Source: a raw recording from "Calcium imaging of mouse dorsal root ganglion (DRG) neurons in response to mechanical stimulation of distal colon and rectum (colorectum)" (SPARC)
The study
The authors image DRGs still connected to the colorectum ex vivo, apply mechanical stimuli (distension, mucosal shear) and then chemicals, to characterise colorectal sensory neurons and map them across spinal levels.

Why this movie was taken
It is one of many routine recordings, not chosen for its content and possibly uneventful. It shows the S1 DRG of a male mouse, 23.8 weeks, saline group. VGLUT2 neurons express GCaMP6f (brighter when calcium rises). The stimulus, read from the file name, is fluid flow along the colorectal lining; its onset is not recorded. Only a small share of the neurons serve the colon. Top: widefield fluorescence, reduced in size. Bottom: the same field aligned, showing each spot's rise over baseline relative to its surroundings (black none, white 4%), lightly smoothed. It hides field-wide changes; focus shifts, movement or debris can light it up, and rings or crescents during tissue shifts are probably dust. 175 frames, 0 to 34.8 s, one kept in 12, so brief events can be missed. Scale not recorded; the record's pixel size and frame rate do not fit this file.

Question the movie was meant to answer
Do any neurons in this ganglion change calcium during mucosal shear, and if so which and when?

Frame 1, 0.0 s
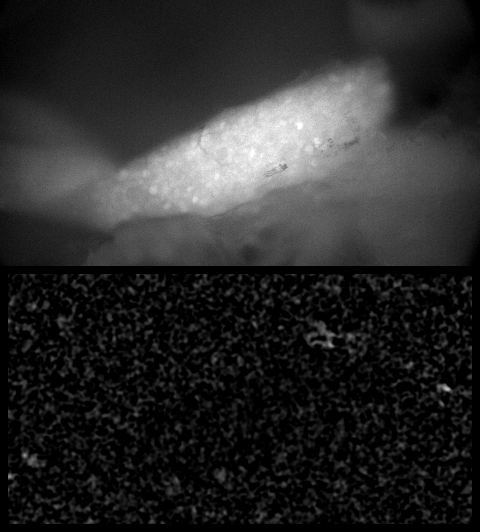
The sensory neurons of this S1 dorsal root ganglion look to be at rest, with no convincing calcium rise in any cell body. The ganglion is the elongated, bright body packed with round somata, and the dimmer band leaving its tapered end is probably a root or nerve. Each neuron's axon splits, one branch reaching a peripheral target and the other the spinal cord. A few of these neurons serve the colorectum; the rest supply other pelvic organs, skin and muscle.

Flow along the mucosa should deform the endings of shear-sensitive afferents and open mechanically gated channels. Spikes would then travel to the ganglion, invade the soma and open voltage-gated calcium channels, so GCaMP6f would brighten in those VGLUT2 neurons. In L6 ganglia imaged this way, single spikes stay distinguishable up to about 4 Hz and faster firing adds up to a larger signal (PMC6513768).

A few somata already outshine their neighbours, but this may reflect more indicator, higher resting calcium or better focus, and is not evidence of firing. On the rise map, the irregular patch lies at the ganglion's border, two compact spots lie beyond its ends, and a faint one sits at its lower margin, so edge movement or debris is likelier than firing. A response should instead be a soma-sized spot within the ganglion that rises and decays in place.

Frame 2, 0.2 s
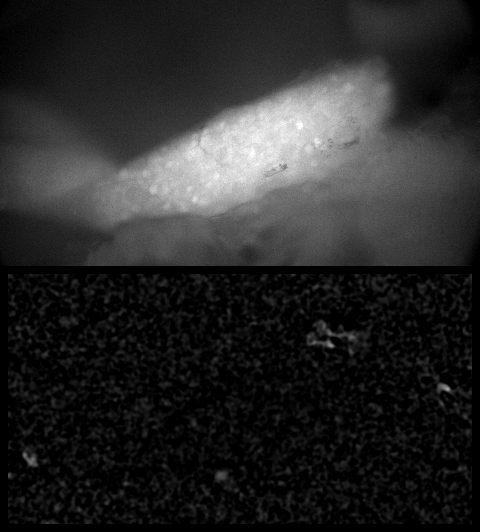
The ganglion stays quiet over this fifth of a second. No soma within its body shows a clear calcium rise, and the neurons that were brightest in the raw image look unchanged. If the mucosal flow has already begun, it has not yet driven a detectable burst in these VGLUT2 neurons. The interval is long enough for the start of a GCaMP6f rise, but too short to rule out a response, and the stimulus may not have started.

The irregular signal along the ganglion's upper border and the spots beyond its ends persist, which fits slight tissue movement or debris better than firing. The faint, roughly soma-sized spot at the lower margin, beside the dark crease, is also unchanged. It could be a marginal neuron or a shifting edge; only a rise and decay in place would favour a neuron.

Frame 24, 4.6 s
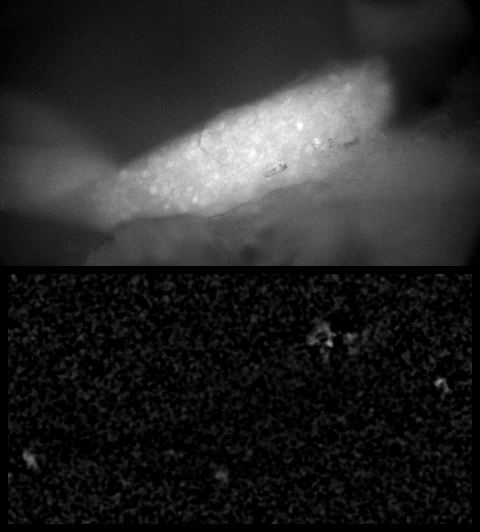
One neuron toward the blunt end of the ganglion, below the irregular border patch, fires a brief burst. Its spot is absent at 1.0 s, up about 5% over its surroundings by 1.4 s, and fades with a time constant near 0.7 s until it is lost at about 2.4 s. A jump within two sampled frames and a slower decay in place are what a VGLUT2 soma shows when spikes let calcium in and pumps and buffers then remove it. The raw image brightens at the same point and the field is still, so neither a shift nor a camera flash explains it.

A second, weaker event follows in the middle of the ganglion, up about 4% at 2.6 s and fading over roughly 1 s. A broader, soma-sized spot on the lower flank, beside dark debris, flickers by 2 to 3.5% near 0.4, 2.2 and 3.8 s. In distension recordings of this ganglion that site brightens by 15% or more, so it is probably a real neuron, here firing a few spikes at a time.

The three do not act together, so this looks like ongoing activity rather than a shared response. The lower-margin spot persists without a clear rise or decay, as an edge would.

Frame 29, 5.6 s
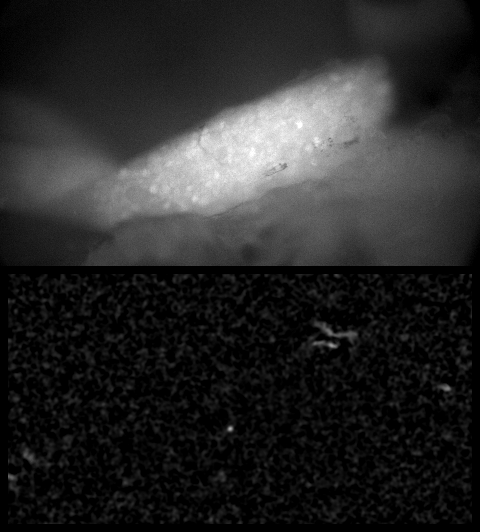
One neuron in the middle of the ganglion starts a calcium rise just as the whole ganglion is tugged. Its compact spot is barely visible at 5.2 s, clear at 5.4 s and brighter at 5.6 s, all in the same place. A growing rise over about 0.4 s would suit several spikes whose calcium entry adds up before the soma can clear it. The other neurons stay quiet, as expected if only a few cells here serve the colon.

The tissue creeps one way until about 5.0 s and then jumps back past its starting point by 5.6 s, a move of roughly a sixth of a soma, as the border patch breaks into streaks. A similar step occurs in another shear recording of this ganglion, whereas distension moves it in a different pattern, so the step may mark the flow starting to pull on the colorectum. That is a guess, because no onset was recorded. A slip this small would change the signal here by only about 1%, less than the rise seen, so the neuron probably began firing within about half a second of the tug. The lower-margin spot fades during the shift, as an edge effect would.

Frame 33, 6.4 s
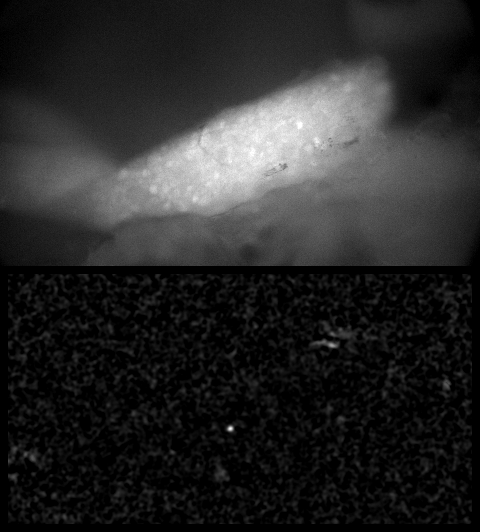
The mid-ganglion candidate is still active and has strengthened, so if it is a VGLUT2 neuron, it is probably still firing. The spot holds its level through 5.8 and 6.0 s, then brightens at 6.2 and 6.4 s to about 5% over its surroundings, without moving. A single spike's calcium signal should already be fading about 1.2 s after onset, so renewed or continuing spikes would be needed to keep calcium entry ahead of pumping and buffering. Sustained firing would suit a slowly adapting afferent, but the flow onset is unknown and the cell's target is unproven.

The ganglion has nearly stopped moving since its step at 5.6 s, so tissue shift cannot account for a signal that keeps growing afterwards.

No other neuron responds convincingly. The lower-flank spot beside the debris brightens weakly from 6.0 s, within the range of its earlier flicker, and the lower-margin spot beside its crease stays dim and unchanged.

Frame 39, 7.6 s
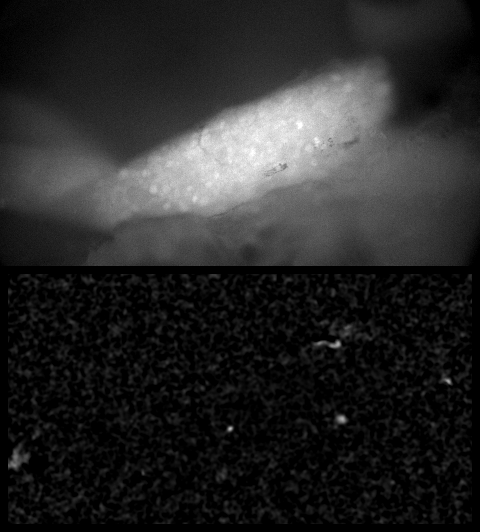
The mid-ganglion candidate falls and recovers in place, as a VGLUT2 neuron would if its firing paused and resumed. It holds through 6.6 s, dims at 6.8 s, drops to about a quarter of its peak by 7.0 to 7.2 s, then climbs again at 7.4 and 7.6 s. That fall is quick, but not too quick for GCaMP6f: in L6 ganglia imaged this way, separate spikes can be told apart up to about 4 Hz (PMC6513768). The ganglion hardly moves meanwhile, so a bright defect slipping in and out of register is unlikely.

The lower-flank neuron now starts its strongest activity yet. Its spot is faint at 6.8 s, clear by 7.0 s and brightest at 7.6 s, up to about 6%, a rise that could reflect calcium accumulating from repeated spikes. It is as broad as a visible soma and round, and it begins about 1.5 s after the ganglion's tug. In a second shear recording of this ganglion the same site is silent until about 1 s after a similar tug, then fires repeatedly. If the tug marks flow onset, this neuron is the best candidate for a shear response.

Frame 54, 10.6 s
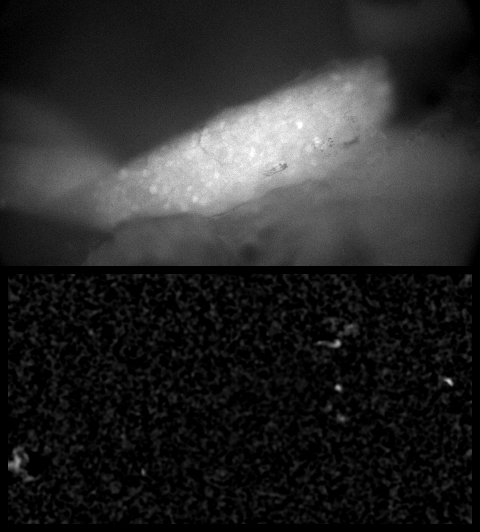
The mid-ganglion candidate finishes its second bout and falls silent, as a VGLUT2 neuron does when its spikes stop and calcium is cleared. It peaks near 8.2 s, dims from 8.8 s and is lost by about 10.0 s, a decay with a time constant a little over 1 s. A weaker spot beside it, toward the blunt end, glows from about 7.8 to 9.2 s. It lies where the brief mid-ganglion event occurred at 2.6 s, so it is probably a neighbouring cell firing again.

The lower-flank neuron peaks near 8.4 s at about 6%, dips at 9.2 s, rises again by 9.8 s, then weakens. Uneven firing explains this better than movement, because the ganglion stays in register throughout.

A third candidate appears between the border patch and the lower flank, faint at 9.6 s, clear at 10.0 s and still bright at 10.6 s, up about 5%. Calcium building up during repeated spikes could produce this, but no decay has been seen. Several neurons are thus active within seconds of the tug, overlapping but not starting together. That could be staggered recruitment by flow or independent firing.

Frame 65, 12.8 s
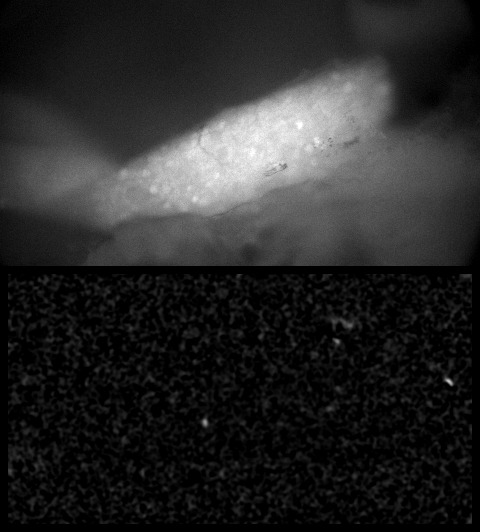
Two neurons toward the blunt half of the ganglion fall quiet together, as somata clearing calcium after their spikes stop would. The lower-flank neuron and the third candidate are both bright at 11.2 to 11.4 s and fade over about a second, to a trace by 12.4 s. The ganglion does not move over these steps, so tissue shift is a poor explanation; a shared drive ending, or coincidence, remains possible. Both spots are round, without the paired dark crescent seen at the border patch, which favours somata over sliding edges.

A new compact spot appears in the middle of the ganglion, faint at 12.6 s and clear at 12.8 s. It lies several spot-widths toward the tapered end from the first mid-ganglion candidate, beside a thin dark line, so it is a different site. A second neuron starting to fire would explain it. The earlier neighbour of the first candidate also flickers at 12.4 s.

Most neurons remain quiet. Activity is passing from one cell to another rather than rising across a group.

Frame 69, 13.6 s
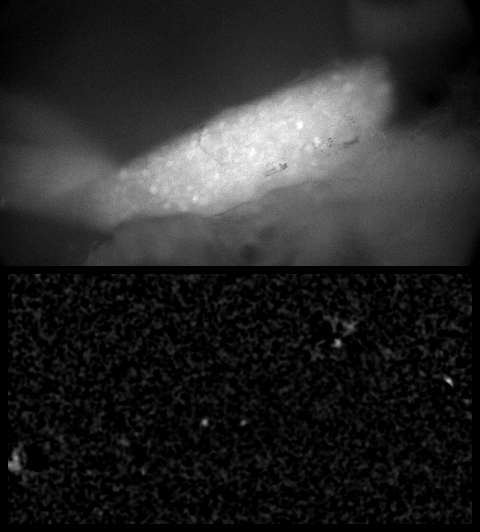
The second mid-ganglion candidate opens its first bout, as a VGLUT2 neuron would when spikes bring in calcium faster than the soma clears it. It peaks at 13.0 to 13.2 s, about 5% over its surroundings, and is dimmer by 13.6 s without moving, which suits spiking that slows. Lasting through five frames argues against a camera flash. It lies beside a thin dark line across the ganglion, but the ganglion is in register here, and a slip as large as the one at 5 s would alter this spot by only about 1% or less.

A fainter spot, toward the blunt end, brightens by about 3% at 13.4 s and lasts to 13.6 s. It is the same neighbouring site that was active at 2.6 and about 8.5 s, so it is probably a cell that fires occasional brief bursts.

The spot beneath the border patch also strengthens. It overlies a visible soma at the edge, but it carries a dark partner and follows the ganglion's position, so a shifting edge explains it better than firing. No shared shear response is established.

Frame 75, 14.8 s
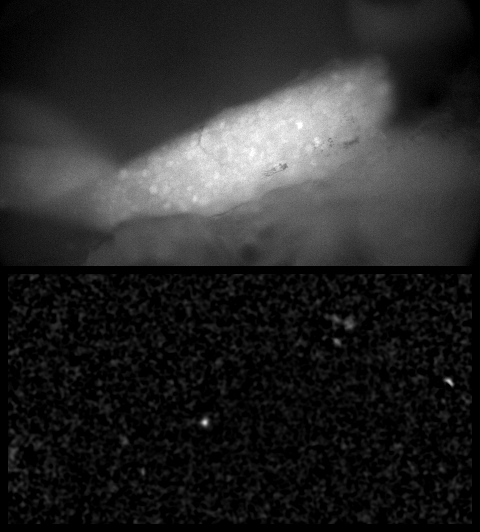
The second mid-ganglion candidate strengthens again, as a VGLUT2 neuron would if its firing picked up and calcium entry outran clearance. It brightens from 13.6 to 14.0 s, then holds its position and most of its level through 14.8 s, so the dimming at 13.6 s was a dip within a bout now lasting about 2 s. Continued spiking would be needed to sustain this. The ganglion stays in register, and the signal beyond the tapered end fades to almost nothing meanwhile, so movement is an unlikely cause.

The fainter spot toward the blunt end declines through 14.0 s and is lost soon after, a decay in place that suits a brief burst. The third candidate, between the border patch and the debris, lights again at 13.8 s, reaches about 3% and fades by 14.8 s. It is the site that was bright from about 9.6 to 12 s, so one cell probably fired a second, shorter burst. Other input or spontaneous firing could drive these cells as well as shear.

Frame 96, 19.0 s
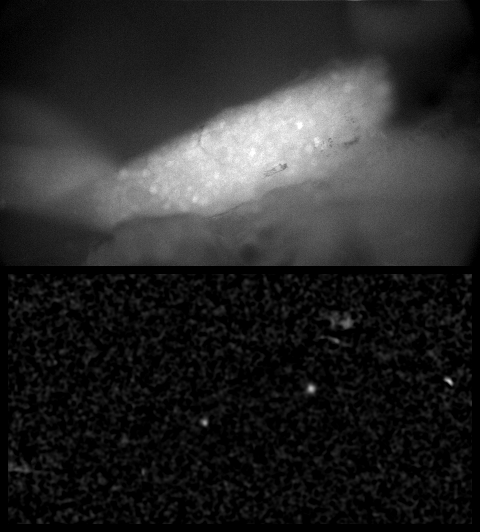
The second mid-ganglion candidate reaches its strongest and steadiest signal yet, then declines, as a VGLUT2 neuron would if it fired for several seconds and then slowed. It is brighter by 15.4 s, holds near 8% over its surroundings through 17.6 s, then dims in place through 18.4 and 19.0 s. That gradual fall suits a soma pumping out and buffering calcium. The streak beneath the border patch changes shape meanwhile while this spot barely alters, and sharpness is steady, so neither movement nor focus explains the fall.

The third candidate fires again, its third bout at the same place: it appears at 15.4 s, is strongest from 15.8 to 16.8 s at about 7%, and is gone by 18.4 s. Its overlap with the mid-ganglion cell could reflect shared drive or chance.

Another neuron, close to the brightest soma, begins to brighten at 18.6 s and is clear by 19.0 s, when the mid-ganglion cell is fading. Most neurons stay quiet, and without a recorded flow onset none can be firmly called shear-responsive.

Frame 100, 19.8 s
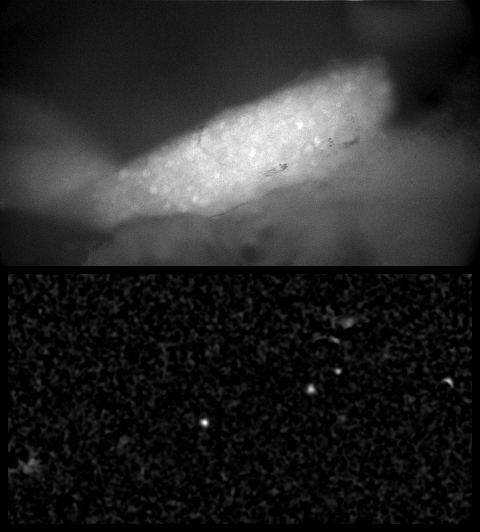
The second mid-ganglion candidate regains its calcium signal before fully clearing it, as a VGLUT2 neuron would if its firing slowed and then picked up. The spot is dim at 19.0 and 19.2 s, brightens in place through 19.4 and 19.6 s, then levels off by 19.8 s at about 7%. A climb over about 0.4 s suits several spikes adding calcium faster than the soma removes it. Image sharpness varies too little over these steps to account for the dip and recovery.

The neuron near the brightest soma stays active, peaking at 19.2 s and dimming slightly, which makes a one-frame flash unlikely. The small cell toward the blunt end that fired near 1.4 s also brightens again at the same place, faint at 19.4 s, clear by 19.6 s and up about 4% by 19.8 s. A return to exactly that site after 18 s is what an intermittently firing soma would do and a drifting particle would not. Three cells are now active together, but their staggered starts and the unknown flow onset still leave shear unproven as the cause.

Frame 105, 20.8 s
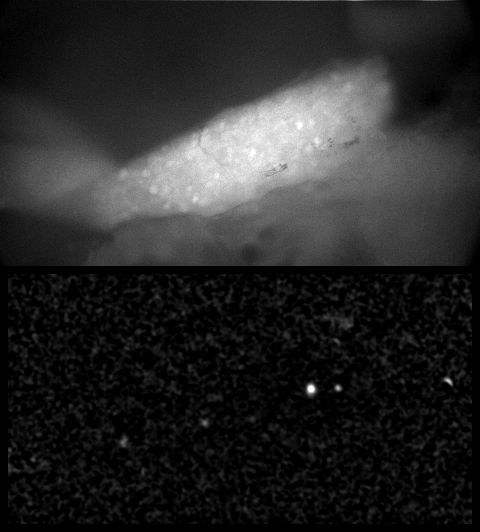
Two candidate neurons now diverge, as independently firing VGLUT2 cells would. The second mid-ganglion candidate fades in place over about 1 s, from bright at 19.8 s to faint by 20.8 s, which suits a soma clearing calcium once its spikes slow or stop. The neuron near the brightest soma climbs to its strongest level yet, over 10% by 20.8 s, as continuing spikes would make it do if calcium entry outran clearance. Opposite changes in a still ganglion argue against a single shift or focus change.

Toward the blunt end, the small cell that lit at 19.6 s clears its signal by about 20.6 s, while the third candidate beside it lights again from 20.4 s. Each spot sits exactly where it was during its earlier bouts, so this handover is two neighbouring cells rather than a moving particle.

A fainter patch near the tapered end, over a visible soma, brightens by 20.4 s and persists. It sits on a steep edge where a tiny slip changes the signal by about 2%, so it is a weak candidate. Staggered activity still does not identify a shear response.

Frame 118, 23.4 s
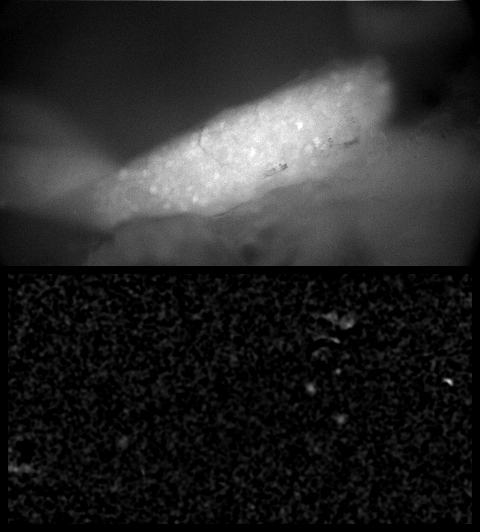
One neuron near the brightest soma completes the clearest calcium transient so far, a rise and fall in place as expected of a VGLUT2 neuron that fires a burst and then slows or stops. Its spot, climbing since about 18.6 s, peaks near 21.2 to 21.4 s at about 13% over its surroundings, dims by 22.0 s and is faint by 22.6 s, with a time constant of about 0.8 s. It is as wide as the visible somata and shows in the raw image as a cell that appears and vanishes. The partial return to about 4% at 23.0 s is probably a few more spikes, since the ganglion neither moves nor blurs then.

The third candidate, active since 20.4 s, fades alongside it, and the small cell toward the blunt end flickers near 21.6 s and again at 23.4 s. The lower-flank neuron brightens twice, near 21.8 and 23.2 s. The second mid-ganglion candidate sinks to a trace by about 22.6 s. The burst near the brightest soma dwarfs the others, which overlap without sharing its time course, so a common shear drive remains unproven.

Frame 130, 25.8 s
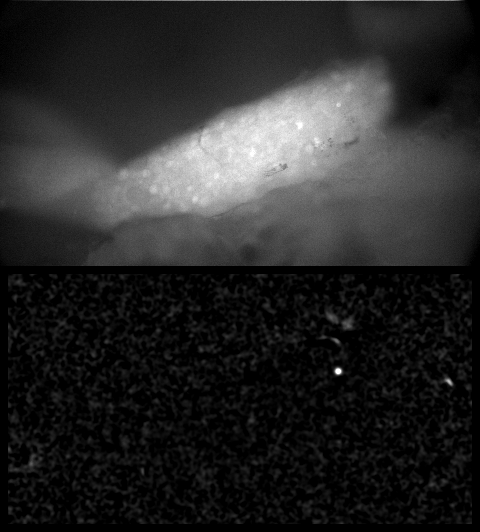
A small neuron toward the blunt end of the ganglion fires its strongest burst, one of the two largest signals of the movie so far. It brightens from 23.4 to 24.2 s, sags through 25.0 s, then climbs steeply at 25.4 and 25.8 s to about 11% over its surroundings, without moving. Renewed spikes adding calcium faster than the soma clears it could do this. It has a clear counterpart in the raw image, a round point about the size of the smaller visible somata. The same point lit and decayed near 1.4 and 19.8 s, so a particle coming into focus is a poor explanation. In earlier work most colorectal neurons are small or medium in diameter (PMC6513768), but size alone does not prove its target.

The neuron near the brightest soma fades by 24.2 s, returns weakly to about 3% at 24.8 s and is gone by 25.4 s. With the ganglion still and sharp, this looks like a last short burst. The second mid-ganglion candidate also flickers near 24.0 s. Most neurons stay quiet, with no shared shear response.

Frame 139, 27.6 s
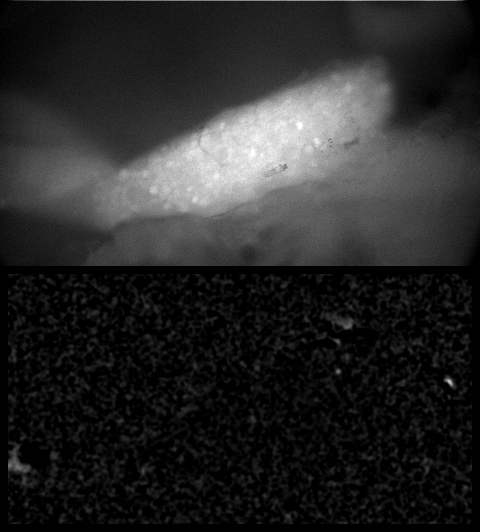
The small cell toward the blunt end now clears its signal in place, completing the rise and fall expected of a VGLUT2 neuron whose firing has slowed or stopped. Its spot peaks at about 26.0 s, dims through 26.4 and 26.8 s, and is weak by 27.6 s. A smooth fall with a time constant near 1.1 s suits a soma pumping out and buffering calcium once spike-driven entry drops. The bright point in the raw image vanishes too, while nearby somata stay visible.

From about 27.0 s the whole ganglion slips back toward the position it held before the tug at 5 s, and the paired bright and dark patch outside the tapered end grows with it. Most of the cell's decay came first, so the slip did not cause it. In another shear recording of this ganglion the same step and return are also about 22 s apart, so the flow may have run from roughly 5 to 27 s. That is an inference from tissue position, not a recorded stimulus.

No other neuron joins the burst. A faint, diffuse patch at the lower margin, some way from the earlier spot there, comes and goes from 26.4 to 27.2 s, as an edge shift could produce.

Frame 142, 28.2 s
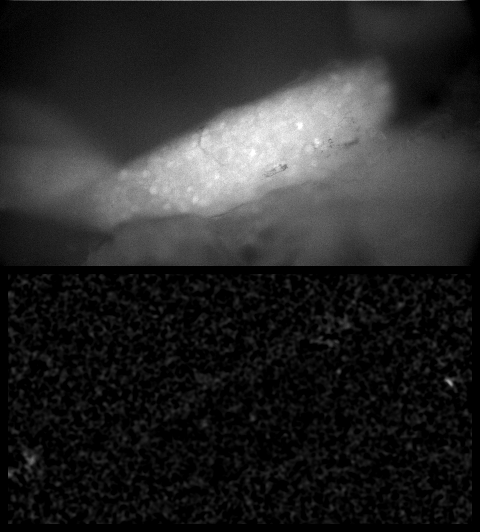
The ganglion settles toward its quietest state in several seconds, with at most a trace of new calcium rise in any VGLUT2 neuron. The small spot toward the blunt end, what remains of the last transient, is still visible at 27.6 and 27.8 s, weakens at 28.0 s and is only a trace by 28.2 s. Its soma is probably clearing the last of its calcium. The border patch and the spot just beneath it fade over the same steps, probably because the ganglion is still easing back toward its earlier position.

In the middle of the ganglion, the second candidate shows a faint spot by 28.2 s, too weak yet to call firing.

Beyond the tapered end, the paired patch collapses by 28.0 s, and a bright patch then appears at 28.2 s where the tissue had been dark. That reversal supports moving tissue or debris rather than axonal calcium. This quiet spell follows the ganglion's slip at about 27 s, as it would if the flow had just stopped, but it is brief and the stimulus timing was not recorded.

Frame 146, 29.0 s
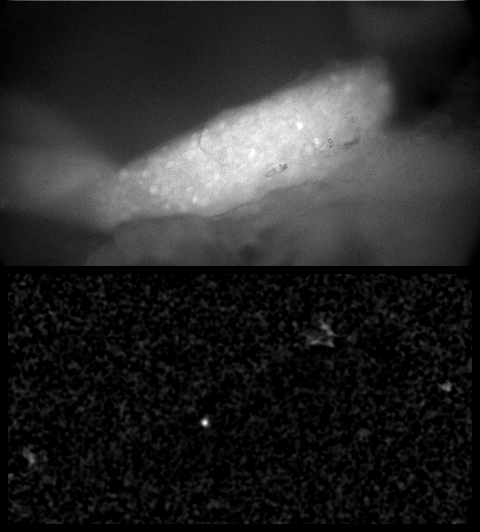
The second mid-ganglion candidate begins another bout of firing, ending the ganglion's brief quiet spell. Its compact spot, a trace at 28.2 s, is clear at 28.4 s, brightens through 28.6 and 28.8 s, and stays bright at 29.0 s without moving. If it is a VGLUT2 neuron, a climb over roughly half a second that then slows suits a train of spikes, with calcium entry first outrunning clearance and then nearly matching it. It is the same site, beside the thin dark line, that was active from about 12.6 to 22 s, so an intermittently active cell is plausible.

The ganglion holds its position and sharpness through the rise, and the spot is round rather than line-shaped, so a shift at the dark line is unlikely. The trace toward the blunt end fades, and no other neuron joins in. This bout comes after the slip that may mark the end of flow. It could be after-discharge or ongoing activity, and one shear-sensitive afferent still cannot be excluded.

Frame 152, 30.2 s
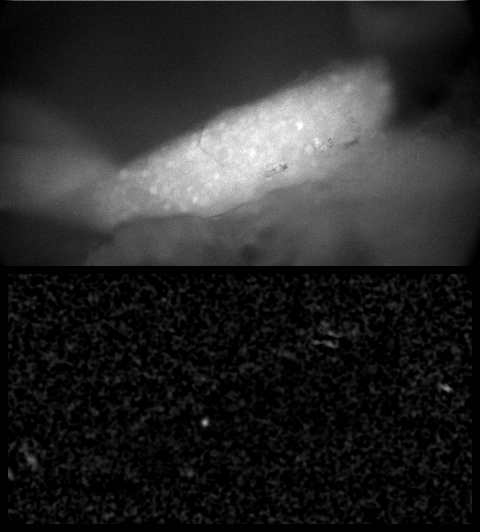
The second mid-ganglion candidate passes the peak of its latest bout and settles at a lower calcium level, as a VGLUT2 neuron would if its firing slowed without stopping. Its spot is strongest at about 29.2 s, dims by 29.6 s, then holds near two thirds of its peak in place to 30.2 s. Reduced spiking could hold calcium at this lower level, with entry again roughly matching pumping and buffering; a soma left with no spikes would be expected to keep fading.

The border patch is still strong when this spot dims, and breaks into streaks only by 30.2 s, when the spot barely changes. The ganglion keeps its position, so shared movement is not the cause.

No other neuron clearly joins it. A faint soma-sized spot appears at the lower margin by 30.2 s, well toward the tapered end from the one seen there early in the recording, so it is a new site. The spot beyond the blunt end lies outside the ganglion. One intermittently active site still does not show a shear response.

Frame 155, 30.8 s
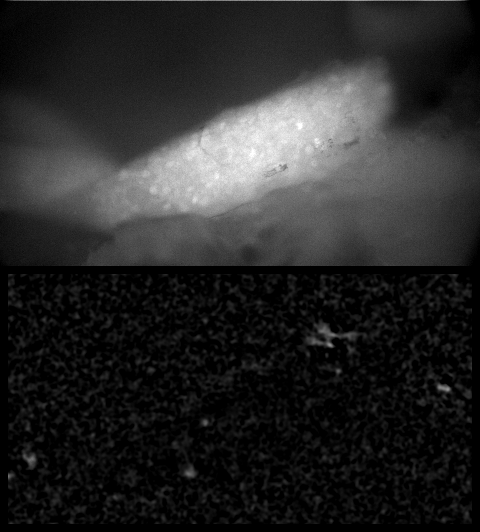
The second mid-ganglion candidate now loses most of its remaining calcium signal, as a VGLUT2 neuron would once its spikes became too sparse to offset pumping and buffering. Its spot dims stepwise in place from 30.2 s and is faint by 30.8 s. A fade over about 0.6 s is plausible for a soma already partly cleared.

The new lower-margin site does the opposite, clear by 30.4 s and strongest at 30.6 s, up nearly 4% over its surroundings. It is roundish, about as wide as a soma, and has no dark partner, while the ganglion holds its position. A marginal neuron firing a short burst could do this, and movement explains it less well, although it has lit only once and lies near the edge.

The small cell toward the blunt end also shows a weak rise at 30.8 s, at the same place as its earlier bursts. No group of neurons joins in, so a shared shear response remains unsupported.

